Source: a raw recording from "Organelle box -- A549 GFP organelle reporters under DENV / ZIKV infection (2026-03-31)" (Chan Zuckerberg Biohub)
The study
Live A549 human lung adenocarcinoma cells, each well carrying one GFP-tagged organelle marker, were imaged in 3D every 6 h on a spinning-disk confocal, in two uninfected wells, a dengue-virus well and a Zika-virus well. The collection allows organelles to be compared across these conditions.

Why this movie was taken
It is one of 9 dengue fields with this marker, all from well C2; nobody chose it for what it shows, and it may be uneventful. Two grey panels show the same field. Left: GFP-tagged TOMM20, marking the mitochondrial outer membrane, as a maximum projection that may not span the cells' whole depth; gamma 0.7, fixed contrast, brightest parts can saturate. Right: label-free phase, one plane. Scale 0.352 µm per pixel. Only 4 frames, at 0, 6, 12 and 18 h after the first; filming began a few hours after virus was added (exact delay and dose not given). No channel reports which cells are infected. Cells can move, divide or detach unseen between frames. Bleaching, drift and focus are uncorrected. Fields of one well may overlap and are not independent replicates.

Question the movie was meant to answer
In a dengue-exposed well, do the distribution, shape or brightness of the mitochondrial marker, or the cells' appearance in phase, change over 18 h, and if so how?

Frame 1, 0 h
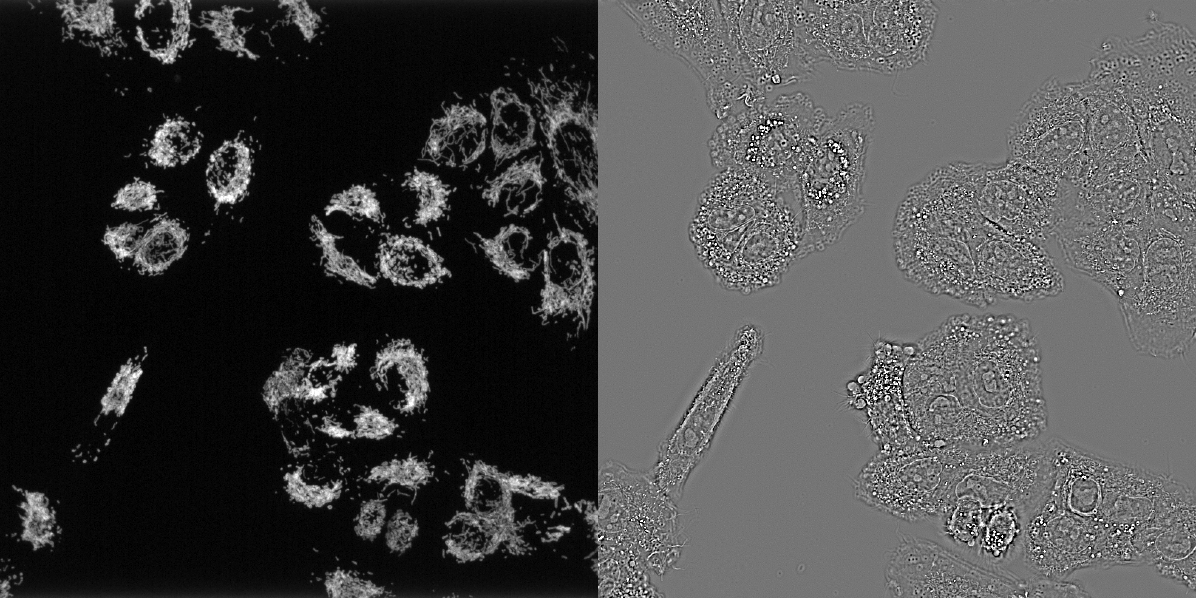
These A549 cells grow as flat epithelial islands, with mitochondria that constantly fuse, divide and travel along microtubules. TOMM20 is a receptor of the protein-import machinery in the outer membrane, so its GFP tag reports where mitochondria lie and how they are shaped, not their membrane potential or respiration. Dengue virus replicates on remodelled ER, which contacts mitochondria, and the outer membrane also carries MAVS, the adaptor for RIG-I antiviral signalling. Other studies report both mitochondrial elongation and fragmentation during dengue infection, so the direction of change is open here.

At this first time point, already hours after virus addition, most cells hold their mitochondria as rings, crescents or caps beside the nucleus, while phase shows thin cytoplasm spreading well beyond them. Network shape varies: cells in the large island have long, separate filaments, whereas one cell in the neighbouring cluster has short rods and dots around and over its nucleus. Most cells remain spread and attached, but one at an island edge is dense and blebbed, suggesting stress, and two have many refractile perinuclear granules, possibly vesicles or lipid droplets. A small, granular pair may be recent daughters. Without an infection marker or an earlier frame, this variety cannot be attributed to dengue; it is the baseline for later comparison.

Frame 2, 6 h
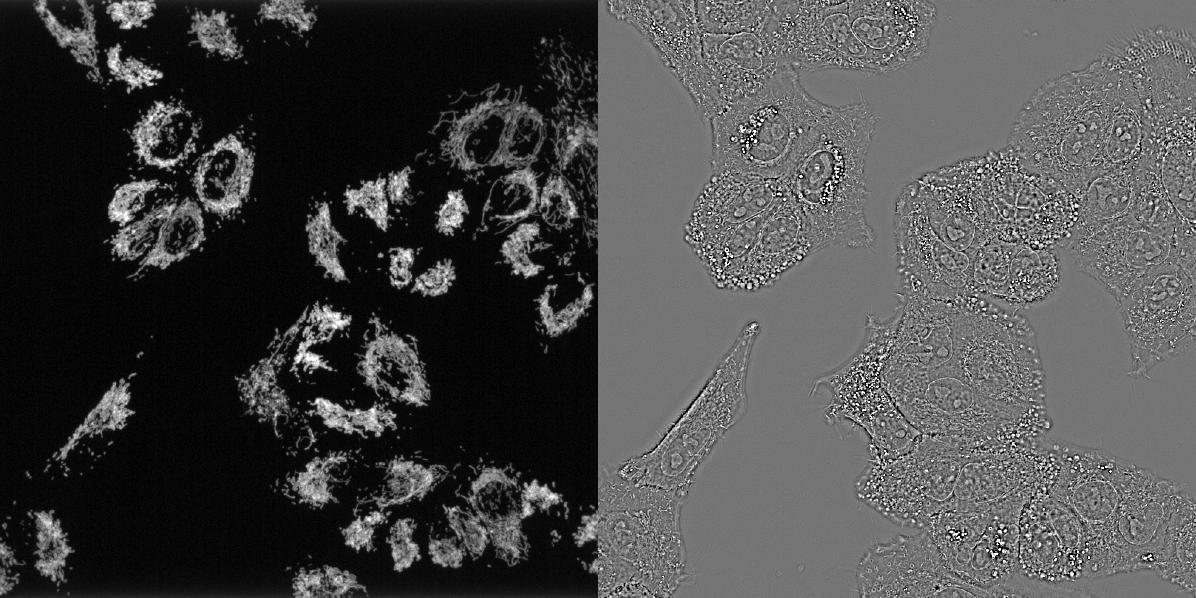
The cells are still growing and moving, and the clearest mitochondrial change probably reflects division rather than infection. In the central cluster, the cell whose short rods ringed its nucleus has been replaced by two small, compact mitochondrial clumps, matched in phase by a pair of small, granular cells. A second such pair probably lies beside it. In the lower cluster the small, granular pair seen at 0 h has flattened: two clumps lie where it stood, and their TOMM20 is clearly brighter than the dim, rounded pair's was. That supports reading them as recent daughters, with part of the brightening due to the cells settling into the imaged depth. Mitosis was not caught, but in other cells mitochondria fragment at mitotic entry and are shared between daughters (PMC8595210), so compact networks here fit recent division.

The dense, blebbed cell has survived: it is now stretched, with pointed protrusions and thin mitochondrial filaments, still packed with granules, so the earlier stress reading weakens in favour of blebbing during movement or respreading. The two granule-rich cells keep their granules, now lined up along one side of the nucleus.

Some large-island cells retain long filaments while others hold dense crescents. With no consistent shift in network shape or TOMM20 brightness, a dengue effect is not evident yet.

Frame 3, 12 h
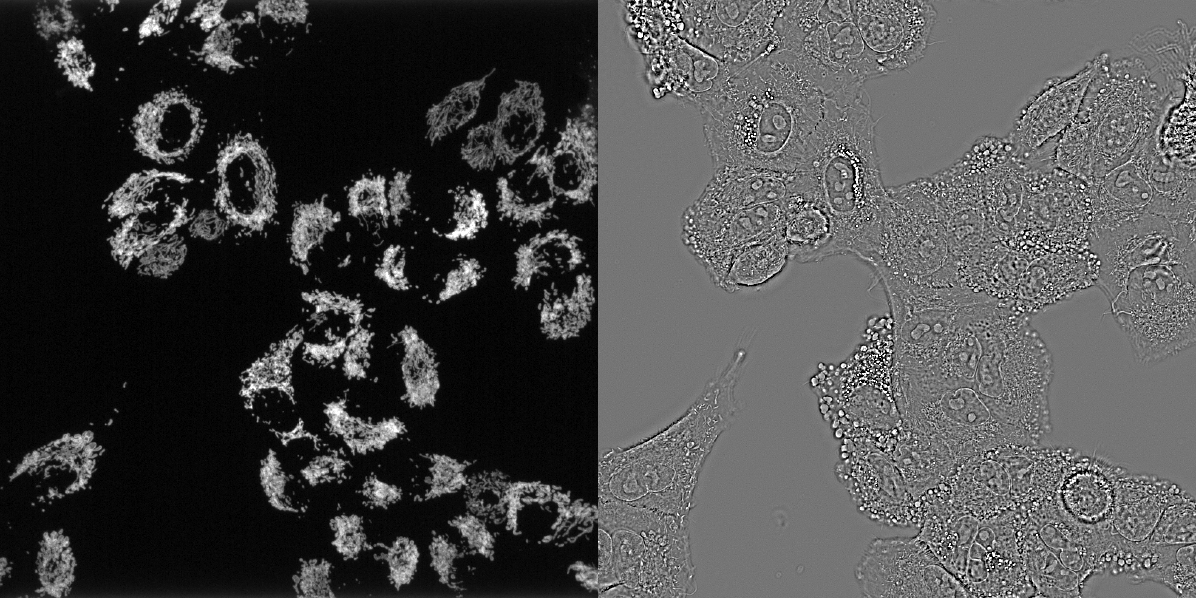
Cells are dividing, and the first coarsely blebbed, possibly dying cells appear. In the lower cluster one cell has rounded up with a sharp refractile rim, and its TOMM20 network is dim and dispersed, as expected in mitosis. Two small rounded cells in the granule-rich cluster also have dim mitochondria, probably a pair completing division; part of that dimness may be their height.

At the far edge of the large island the thin, spread margin has withdrawn, and a dense, refractile body stands there with only hazy, scattered TOMM20. In the uppermost island a margin cell has also contracted into coarse blebs, with dim, short mitochondria. Apoptosis or reversible contraction could produce either; one frame cannot say which.

Some central cells seem to carry thicker rods than at 6 h, but mitochondria across the field have not shortened measurably. In the upper large island, three compact networks lie where two wide ones were, still woven from long filaments, which fits retraction or a division better than fragmentation. Crescents and rings still hug the other nuclei.

The formerly stretched cell is beaded with blebs again, yet its network remains connected and is brighter than at 6 h, so blebbing alone does not show that it is dying. Cells have spread, joining two clusters, and the isolated spindle cell has flattened. Nothing yet separates dengue from growth and ordinary stress.

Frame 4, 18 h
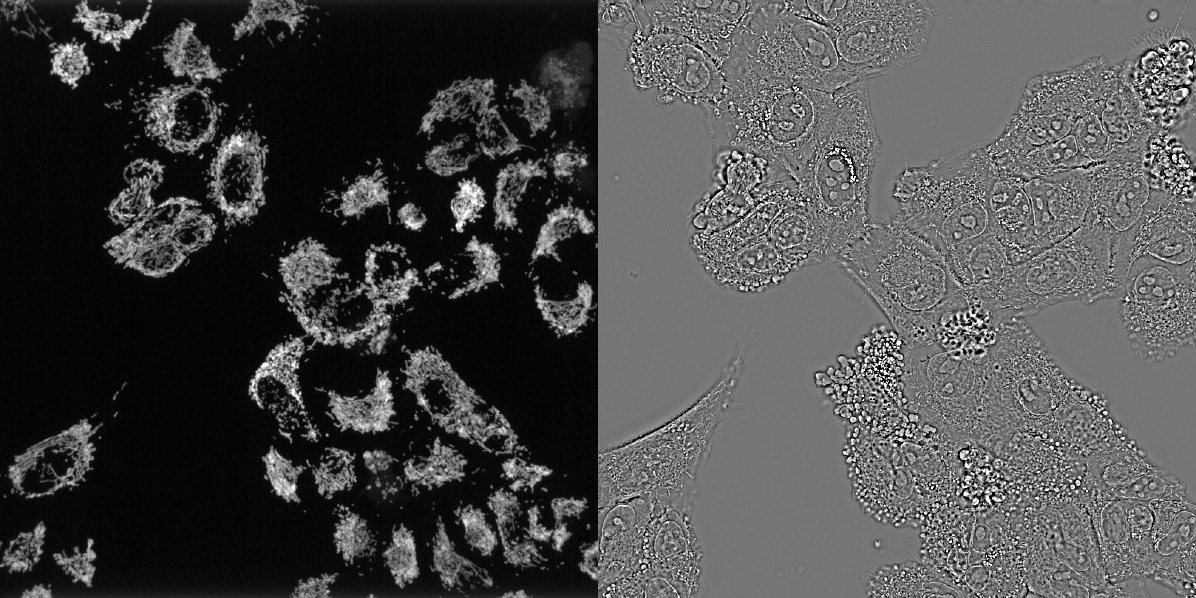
Probable cell death has spread alongside continued division. More cells or remnants are now clustered balls of blebs. Two of them, one in the central island and one below it, coincide with dim, blurred TOMM20 and scattered blobs. At the far edge of the large island, where one dense body stood at 12 h, there are two; the larger has only diffuse haze with specks, as if the outer-membrane network has broken up. This fits apoptosis, though height above the focal range would also dim them. In the uppermost island, by contrast, the coarsely blebbed cell is gone and flat cells lie there.

The repeatedly blebbing cell has more blebs, its TOMM20 is brighter still while the field's average is not, and part of its network is now separate dots, as expected if it is contracting and its mitochondria are dividing. Nearby, some mitochondria look like swollen spheres or small rings, possibly from stress. These changes stay local: the spindle cell and an upper island show long filaments.

The rounded cells from 12 h are gone and flat cells with normal networks occupy their places, supporting mitosis. On the other side of the granule-rich cluster, two rounded, blebbed bodies keep sharp filamentous networks, so they may be new daughters or contracted cells rather than remnants. One granule-rich cell has lost most of its coarse granules.

Dengue could cause this death, but crowding, imaging stress or ordinary turnover could too; this field has no marker of which cells are infected.

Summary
A549 mitochondria form a network that motors spread along microtubules and that fusion and fission reshape; TOMM20-GFP shows where this network lies and its form, not its function. At 0 h most cells kept mitochondria as rings or caps around the nucleus, from long filaments to short rods. By 6 h a small granular pair had flattened and brightened, and other pairs of compact networks suggested recent division. At 12 h a rounded cell in the lower cluster and two in the granule-rich cluster had dim mitochondria, probably in or leaving mitosis; flat cells with ordinary networks stood there at 18 h. Islands spread and joined throughout, and the area filled by mitochondria rose by about 30%. Coarsely blebbed bodies first appeared at 12 h, at the edges of two islands, and were more numerous at 18 h, some with only hazy or scattered TOMM20, probably dying cells. One cell at an island edge blebbed at 0, 12 and 18 h but kept mitochondria.

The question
Partly. This field changed, but the movie cannot say whether dengue caused it. TOMM20 showed no field-wide shift in distribution, shape or brightness: most cells kept perinuclear networks, mitochondrial length did not fall, and brightness within mitochondria stayed within a few per cent, much as in three uninfected fields. The clearest change was local and in phase: dense blebbed bodies rose from one at 0 and 6 h to three at 12 h and five at 18 h, several with dim or diffuse TOMM20, and a few mitochondria were swollen or dotted. The uninfected fields had none or one and no such rise, but neither of two other dengue fields showed a comparable rise in count, so this may be a feature of the field. Division explains much of the compaction at 6 h and dimness at 12 h. Unmarked infection, six-hour gaps and few, non-independent fields leave a modest or infected-cell-only effect undetected.

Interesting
1. The edge cell was blebbed at 0 h, stretched at 6 h, and blebbed again at 12 and 18 h. Its TOMM20 signal grew about half again brighter from 6 to 18 h while the field's did not, and its network partly broke into dots. Its blebs may be driven by cortical contraction, which would also concentrate mitochondria, or it may be dying slowly. Its persistence is fairly certain, the cause is not. Minute-scale imaging with annexin V, a caspase reporter and a ROCK inhibitor would test this.

2. Two neighbouring cells carried refractile perinuclear granules at 0 h; these lined one side of the nucleus by 6 h, and one cell had lost most of its coarse granules by 18 h while keeping its mitochondria. Lipid droplets being consumed is one guess, vacuole clearance or a focus change another. Lipid and lysosome dyes, plus dengue antigen staining, would distinguish them.

3. Some mitochondria in the central island looked like small rings or swollen spheres at 18 h, possibly from stress or calcium overload. Confidence is low at this resolution, and one cell of that cluster already held short rods and dots at 0 h. Finer z-stacks, a membrane-potential dye and dengue staining, compared with uninfected wells, would test it.

